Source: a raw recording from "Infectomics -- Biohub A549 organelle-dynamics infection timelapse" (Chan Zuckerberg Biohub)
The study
Live A549 human lung adenocarcinoma cells carrying fluorescent organelle reporters are imaged in 3D over time on Mantis, a label-free and light-sheet fluorescence microscope, uninfected or infected with Zika or dengue virus. With this marker the listed conditions are uninfected control and dengue virus at MOI 5, 12 fields each.

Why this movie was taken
It is one of many fields collected to follow organelles during infection; it was not chosen for what it shows. These cells were given dengue virus at MOI 5. Top: green, TOMM20 (mitochondria). The archive lists a viral sensor (magenta), but this well shows only background there, so no channel reports which cells are infected. Bottom: label-free phase of the same field, one plane. 50 frames, 28 min apart, from 4.5 to 27.37 h after infection (taking the archive's hours post perturbation as the first frame); 0.189 µm per pixel. Fluorescence is a projection that may not span the whole cell depth, reduced in size, gamma 0.7, fixed contrast; the brightest parts can saturate. Bleaching, drift and focus are uncorrected. Fields of one well may overlap.

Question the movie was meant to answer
What, if anything, happens to the mitochondrial signal and to cell shape and behaviour over this period after dengue virus is added?

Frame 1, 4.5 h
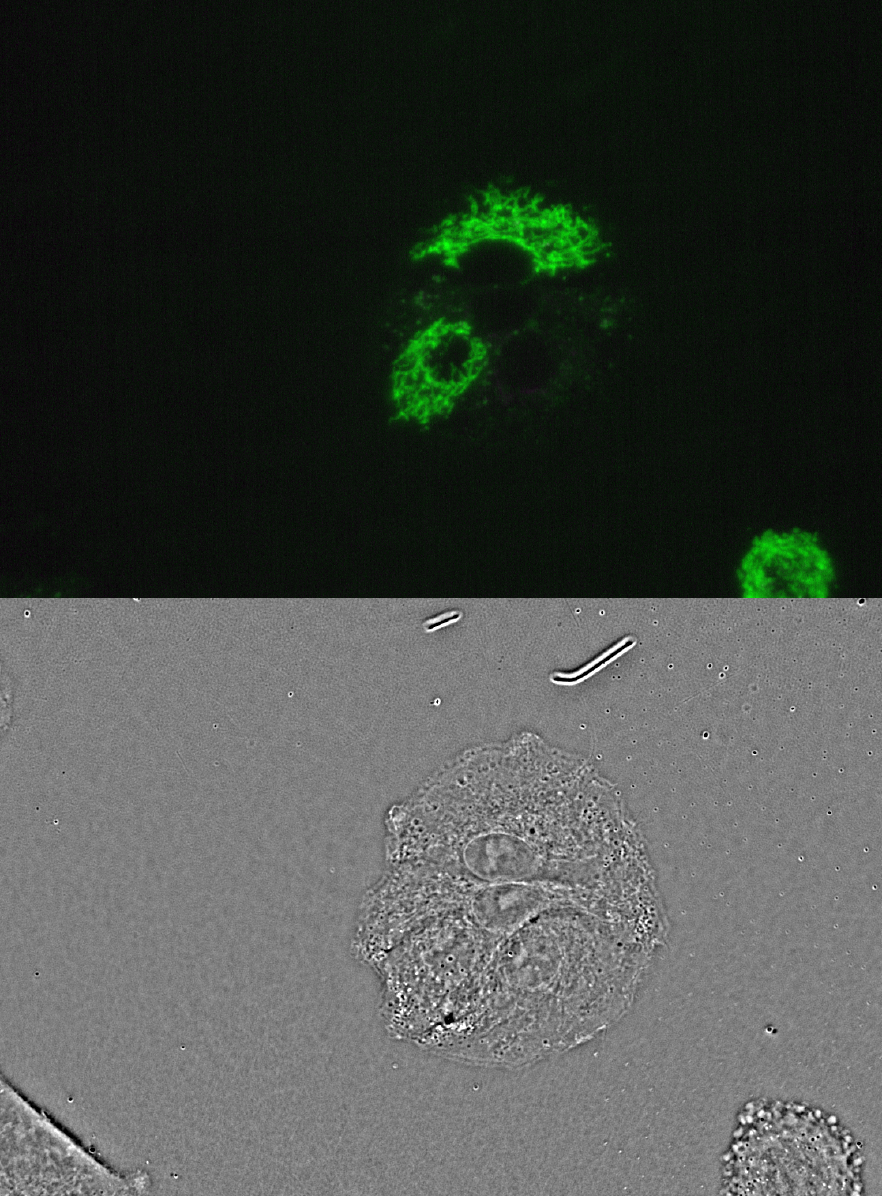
A549 cells, derived from alveolar-type epithelium, grow here as an adherent island of about four flattened cells, judging by the nuclei in phase, with other cells at the field's edges. TOMM20, an import receptor in the mitochondrial outer membrane, reports where mitochondria lie and how they are shaped, but not their membrane potential or respiration. Mitochondria normally fuse, divide and travel along microtubules, so their network follows both cell shape and stress.

Dengue virus enters by endocytosis and replicates on remodelled ER membranes, which contact mitochondria. Other studies report both mitochondrial elongation (through reduced DRP1 activity) and fragmentation (through mitofusin cleavage), so either outcome is plausible. Without a working sensor, infection of any given cell remains unknown, even at MOI 5.

At 4.5 h, probably around entry and early translation, the island looks healthy: its cells are spread, with smooth nuclear outlines and clear nucleoli. Two members carry dense, branched, largely tubular mitochondria, one capping one side of its nucleus, the other encircling it. Their neighbours are nearly dark, probably because reporter expression varies rather than because they lack mitochondria. The compact cell near the lower edge has crowded mitochondria and a rim of refractile bumps; it could be poorly spread, rounding for division or stressed.

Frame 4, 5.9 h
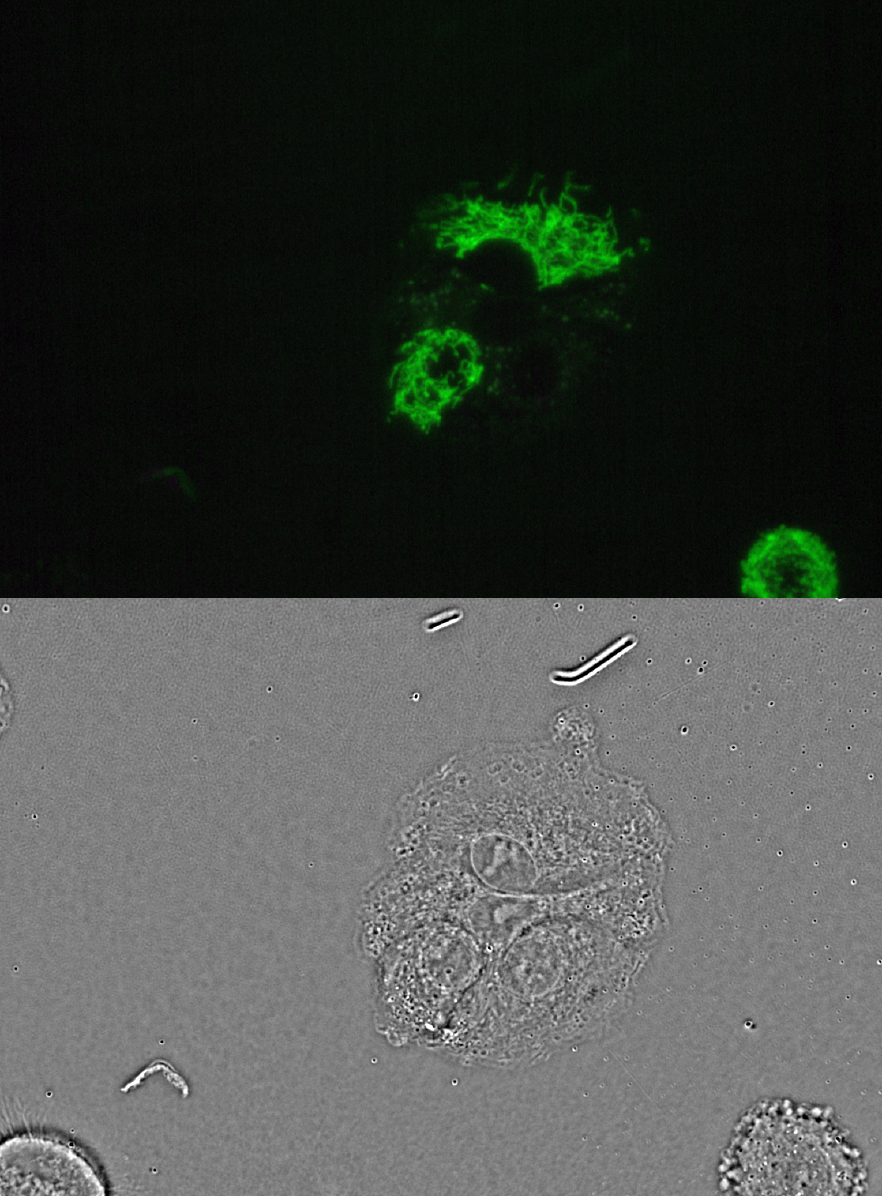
The upper bright cell is remodelling its free edge and sending mitochondria toward it. A ruffled tuft appears there by 5.4 h and becomes a knob on a short neck by 5.9 h, while thin, long TOMM20-labelled tubules extend outward from the perinuclear mass. Microtubule-based transport probably moves them, although sharper focus could exaggerate their length. Its island neighbour keeps a tubular network around the nucleus, so neither cell shows widespread fragmentation. Motility and normal mitochondrial dynamics explain this without invoking virus.

The cell at the lower-left edge, flat through 5.4 h, has rounded up by 5.9 h, leaving fine retraction fibres along its former footprint. Such fast rounding with fibres still anchored suits mitotic entry, in which cells disassemble most adhesions and stiffen their cortex, but detachment or early death remains possible until it divides or respreads.

The compact cell keeps its bumpy rim and mitochondrial ring without dividing, making mitotic rounding less likely there.

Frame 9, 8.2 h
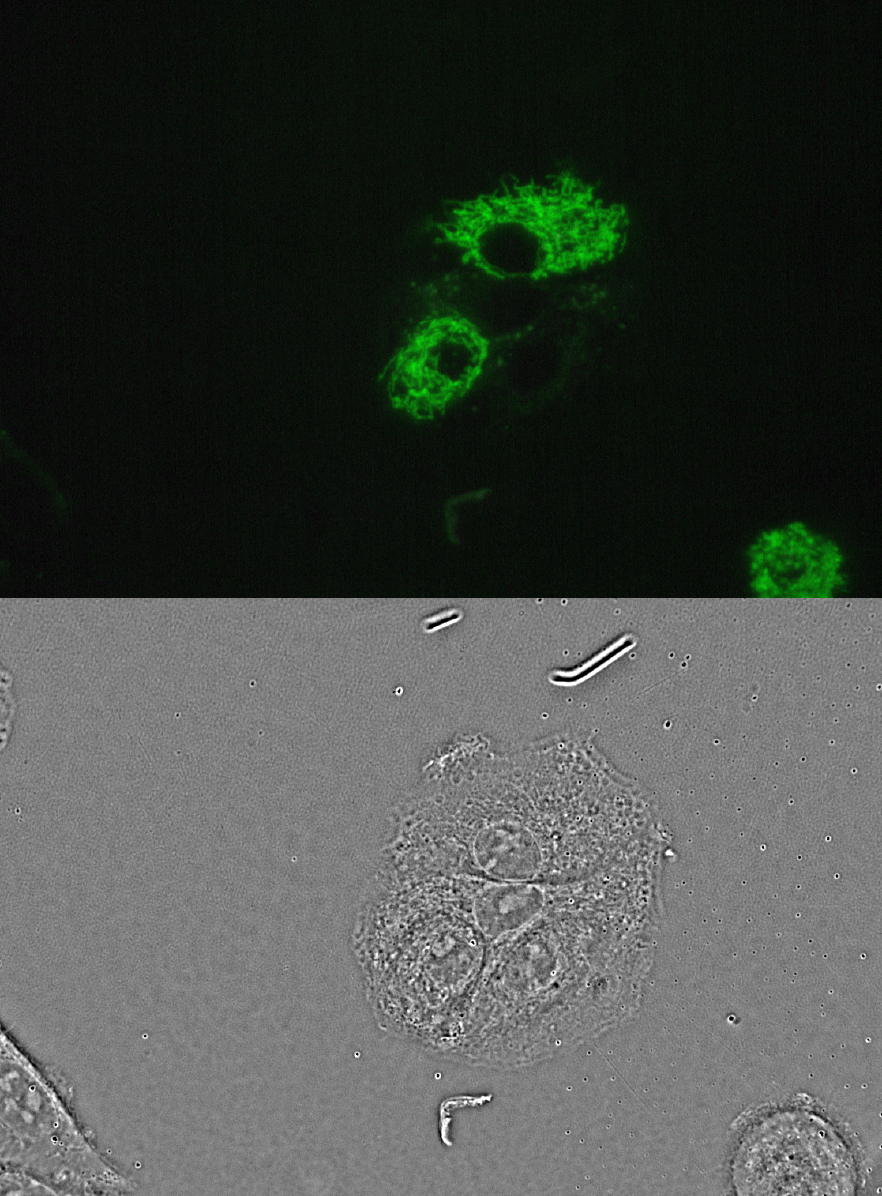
The lower-left cell's rounding at 5.9 h was almost certainly mitosis. By 6.4 h a dark new boundary separates two flattened bodies where one cell had been. The one nearer the field's interior shows an interphase-like nucleus with nucleoli by 6.8 h, and a second nuclear outline is visible below the boundary, at the field's edge, by 8.2 h. The outer daughter is partly cut off, but respreading within a frame and two separate nuclei argue against death or simple detachment.

The compact cell changes late. It keeps its bumpy rim through 7.8 h, then by 8.2 h loses most bumps and gains a thin, ruffled margin, as if its cortex is relaxing and actin-driven spreading has begun. Its TOMM20 ring becomes patchier and its dark centre less distinct, perhaps as the cell flattens, though focus may contribute.

The upper island cell resorbs its knob by 6.4 h, and ruffles then come and go around the island. Its mitochondria extend long tubules at 7.3–7.8 h and spread from a cap to surround the nucleus by 8.2 h. Both bright island cells keep tubular networks, giving no clear sign of a dengue effect.

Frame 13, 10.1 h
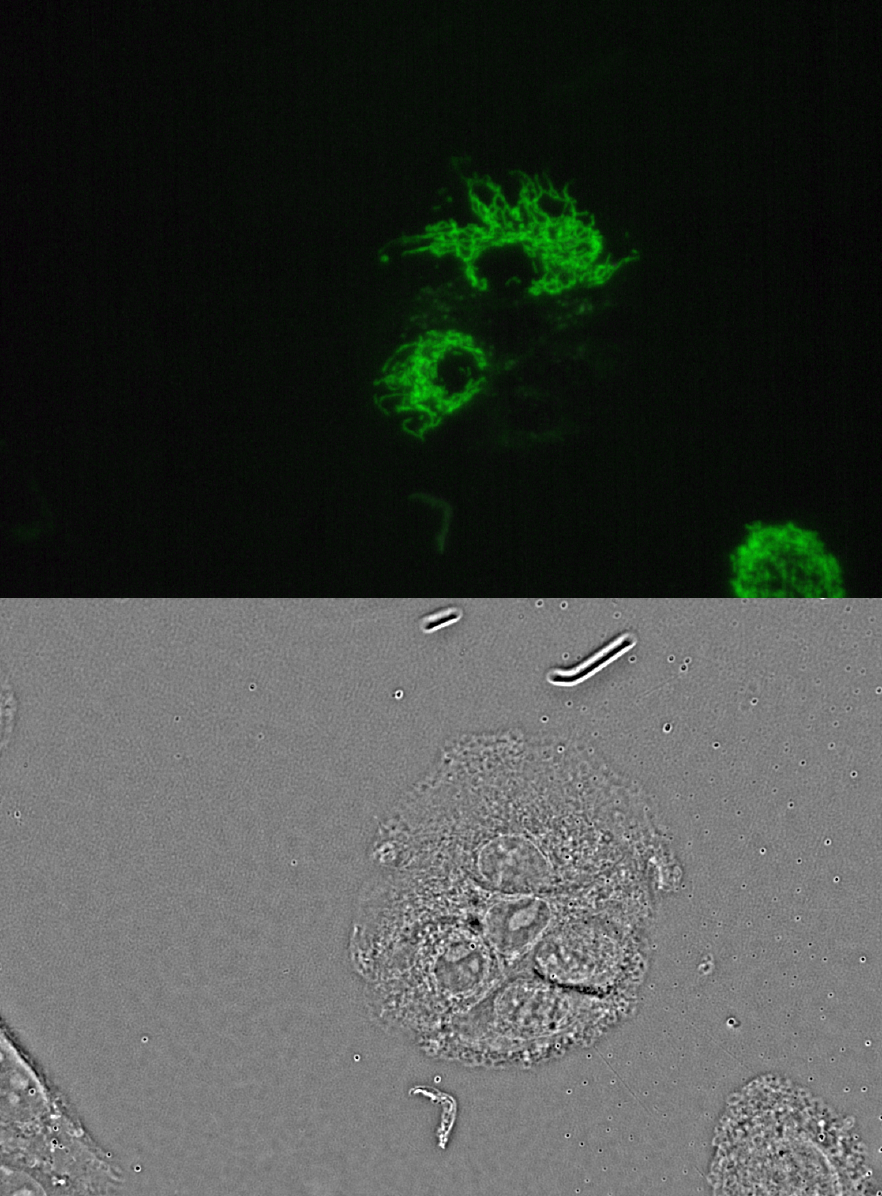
A nearly dark island cell completes division, showing that the cell cycle still runs here at 10 h. It is flat at 8.7 h, a smooth refractile ball at 9.2 h, and two daughters by 9.6 h. By 10.1 h both have respread inside the island, each with an interphase-like nucleus and nucleoli, divided by a dark new boundary. Rounding probably reflects cortical stiffening under CDK1 control, and respreading its reversal after mitotic exit. Its weak reporter hides how mitochondria were shared out, and its infection status is unknown. It follows the same course as the lower-left division: one frame as a ball, then two bodies with a dark boundary between them.

The compact cell continues to flatten, with a broader granular margin and a nuclear outline now visible, supporting spreading rather than death. Its mitochondria remain crowded.

The upper bright cell spreads a broad lamella while its mitochondria extend into longer, looser tubules. Spreading and microtubule transport could explain this; dengue-linked elongation is possible but untested. Its bright neighbour also stays tubular, without widespread fragmentation.

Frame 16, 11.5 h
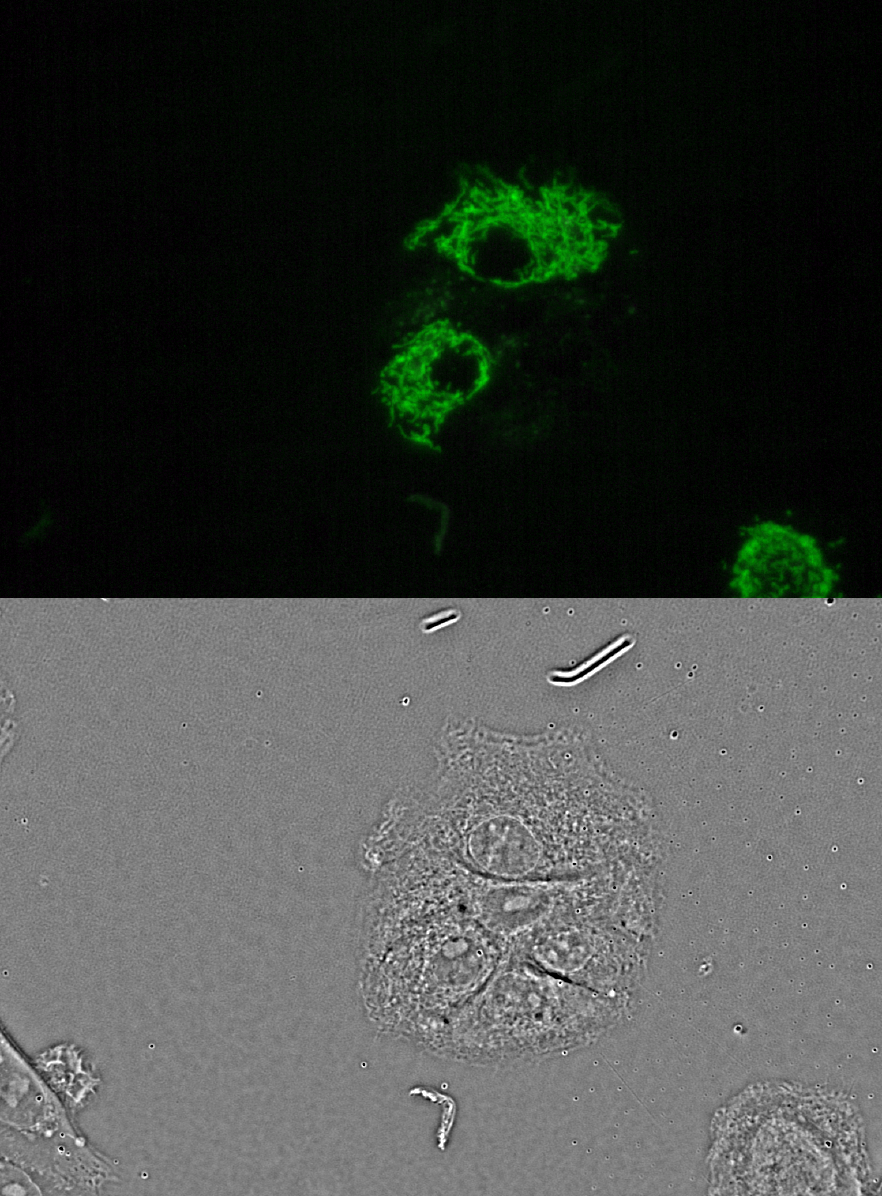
The upper bright cell has shifted from broad spreading to a more contracted shape, drawing its mitochondria back around the nucleus. Small ruffles appear on its free margin at 10.6 h, and by 11.0–11.5 h that edge bows inward between two protruding corners. Such arcs usually form where actomyosin tension pulls membrane between anchored adhesions. Its long outward tubules shorten in reach after 10.6 h, and TOMM20 now fully rings the nucleus. The mitochondria remain tubular, so this looks like repositioning with cell shape rather than fragmentation, and it weakens the idea of steady dengue-linked elongation. A dark line sharpens along its border with the cell beneath, perhaps a taut or folded junction.

The two daughters stay flat and separate, supporting a completed division. The compact cell's nucleus shows more clearly, and a few mitochondria now lie just outside its dense mass, consistent with continued spreading.

The lower-left cell puts out a tuft at 11.0 h that becomes strongly ruffled by 11.5 h, probably actin-driven protrusion; a bleb is less likely given its folds.

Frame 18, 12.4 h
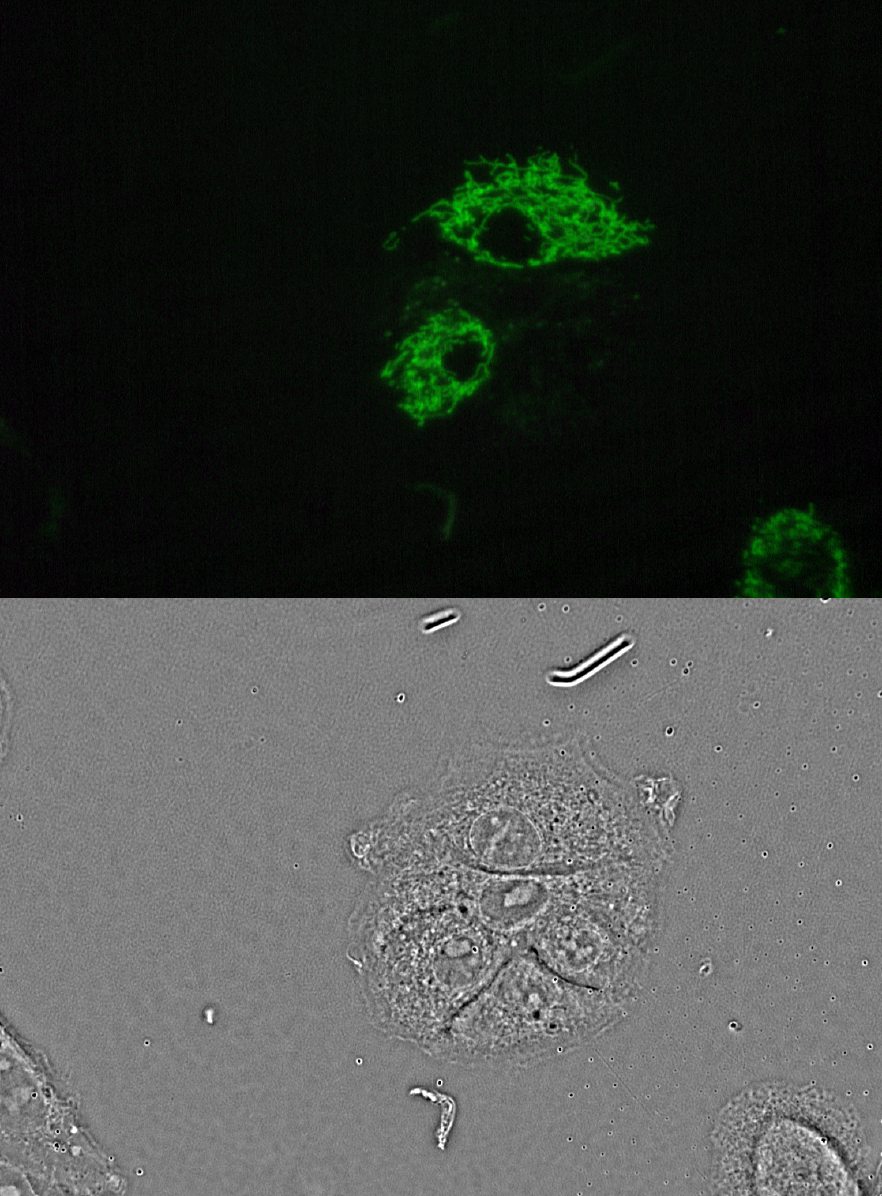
The upper bright cell is testing its free margin with short-lived protrusions. The bowed edge partly flattens, a ruffled tuft rises at one corner by 12.0 h and is gone by 12.4 h, when a larger one has formed at the opposite shoulder. Such switching suggests local bursts of actin assembly, probably Rac-driven, without committed migration. Its mitochondria follow the shape change, extending toward that shoulder as a looser, still tubular mesh. A few short or looped pieces lie at the periphery, too few to indicate general fragmentation. The mesh's reversal from the earlier retraction again favours shape-linked repositioning over a steady dengue effect.

The lower-left cell has withdrawn its tuft by 12.0 h, supporting a transient ruffle.

The compact cell seems to be starting to round. At 12.0 h it is still evenly flat; by 12.4 h a smooth mass with a refractile edge and a dark flank has risen inside its still-spread, granular margin. Its TOMM20 dims to a thinner ring around that mass, probably because mitochondria are displaced or lifted from best focus. Within the island, the daughters stay flat and the dark borders between cells lengthen, perhaps through junctional tension or overlap.

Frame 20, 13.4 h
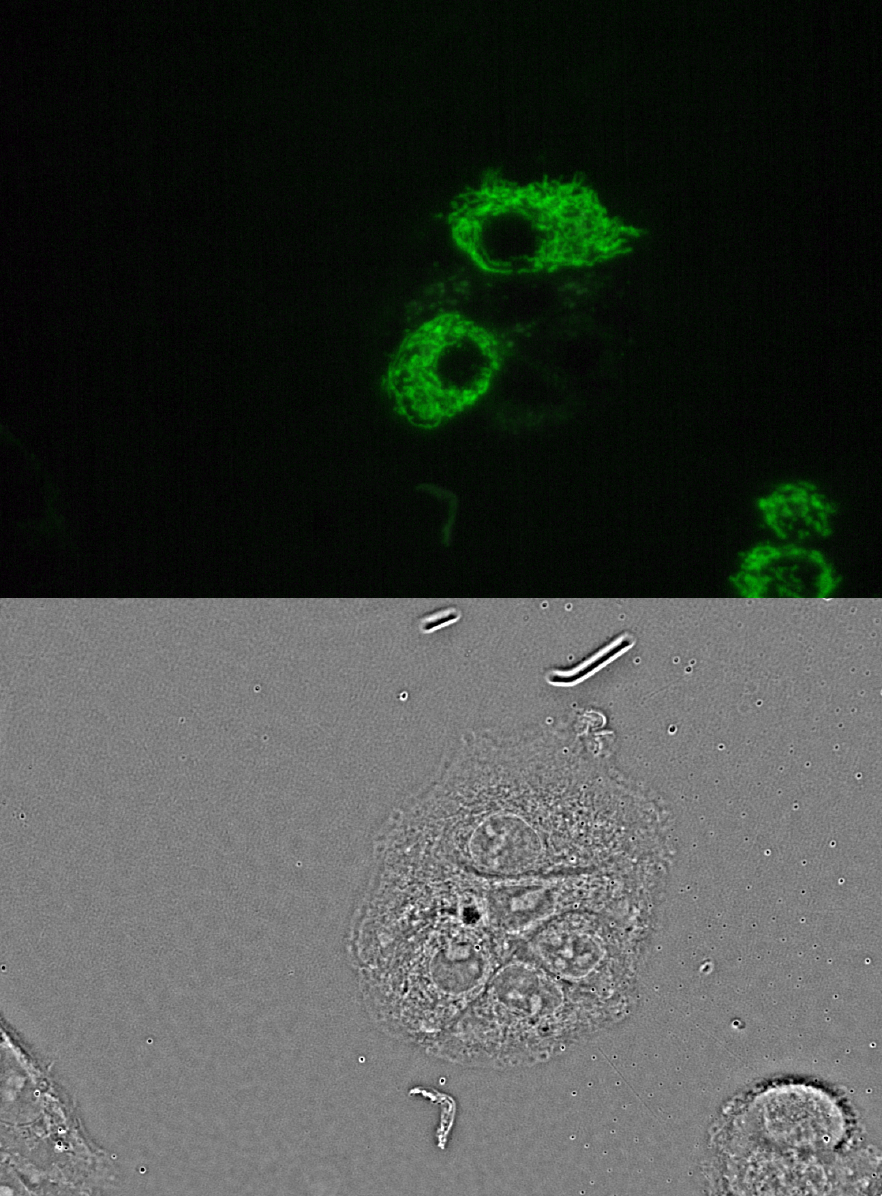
The compact cell near the lower edge has divided. It rounds up by 12.9 h, leaving a fringe of short spikes that look like retraction fibres, while its TOMM20 ring becomes scattered, short mitochondrial elements. By 13.4 h TOMM20 lies in two separate masses, and one daughter still has a refractile edge. Mitochondria are thus visibly shared between daughters, although the field edge cuts off one. In other cells, CDK1-driven DRP1 activity fragments mitochondria at mitosis, so this short form probably reflects the cell cycle rather than dengue damage. The raised centre seen at 12.4 h fits the start of this rounding.

The upper bright cell withdraws its peripheral mitochondria into a denser, still tubular mesh, while its ruffling shifts to the outer margin, continuing its shape-linked repositioning. Its neighbour's mitochondria also pack more evenly around the nucleus.

Within the island, dark inclusions enlarge beside the dim cell's nucleus, possibly vesicles or lipid. Dark borders between the earlier daughters soften, through relaxation or focus.

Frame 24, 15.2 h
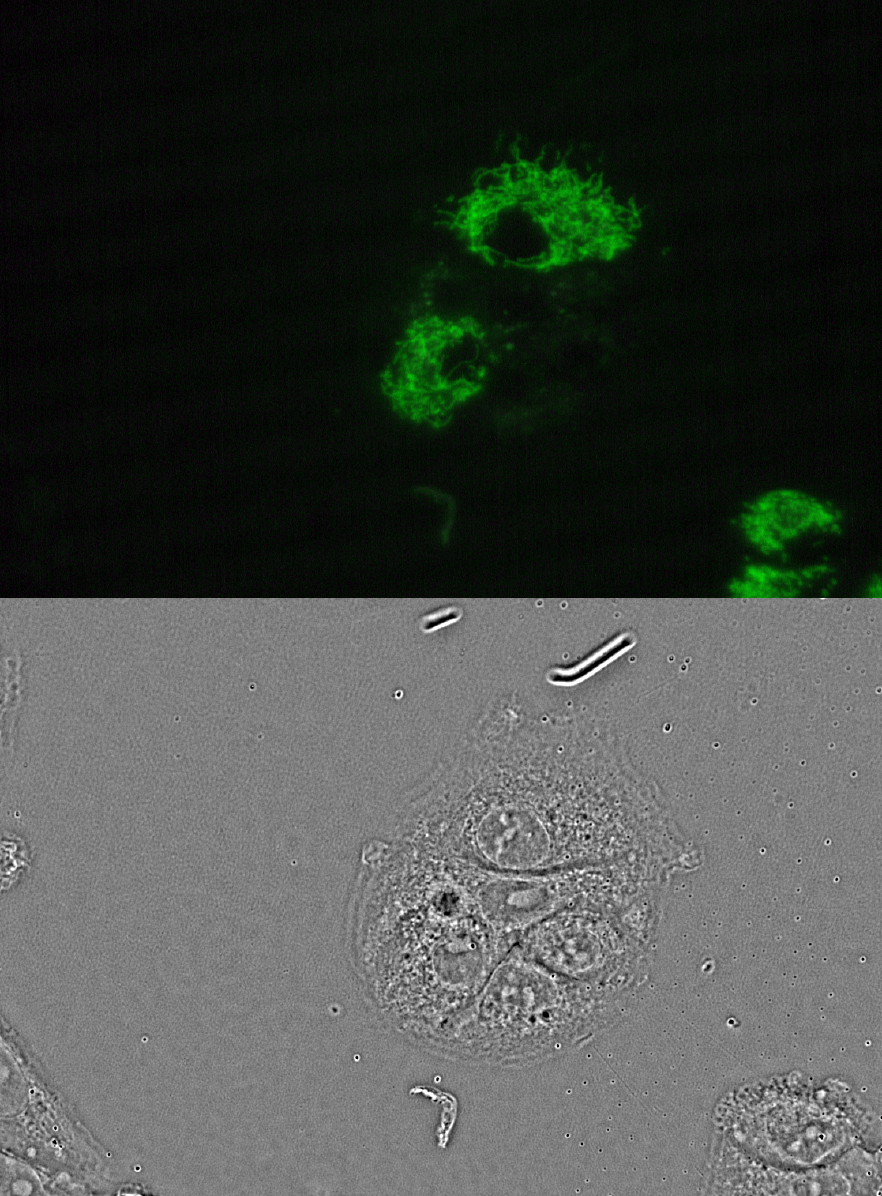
The two newborn daughters near the lower edge are returning to interphase. The visible one respreads, and by 15.2 h it has an oval nucleus with nucleoli and a clear border with its sister, though small bumps persist along its margin. Its scattered mitochondrial pieces gather from 13.8 h into a denser, more continuous mesh beside the nucleus. Post-mitotic fusion probably contributes, though crowding could look similar. This recovery supports cell-cycle fragmentation over lasting dengue damage.

The upper bright cell enlarges its ruffle at 13.8 h, loses it by 14.3 h, then draws its free margin into a peak with inward-bowed sides. By 14.8–15.2 h its mitochondria send long, separate tubules toward that margin, reversing the earlier compaction, probably along microtubules.

Its bright neighbour's even ring becomes lopsided, thinning on one side of the nucleus, where fine tubules cross over or under it. The dark inclusion in the island loosens into a granular cluster, possibly vesicles rearranging. Neither bright cell shows general fragmentation.

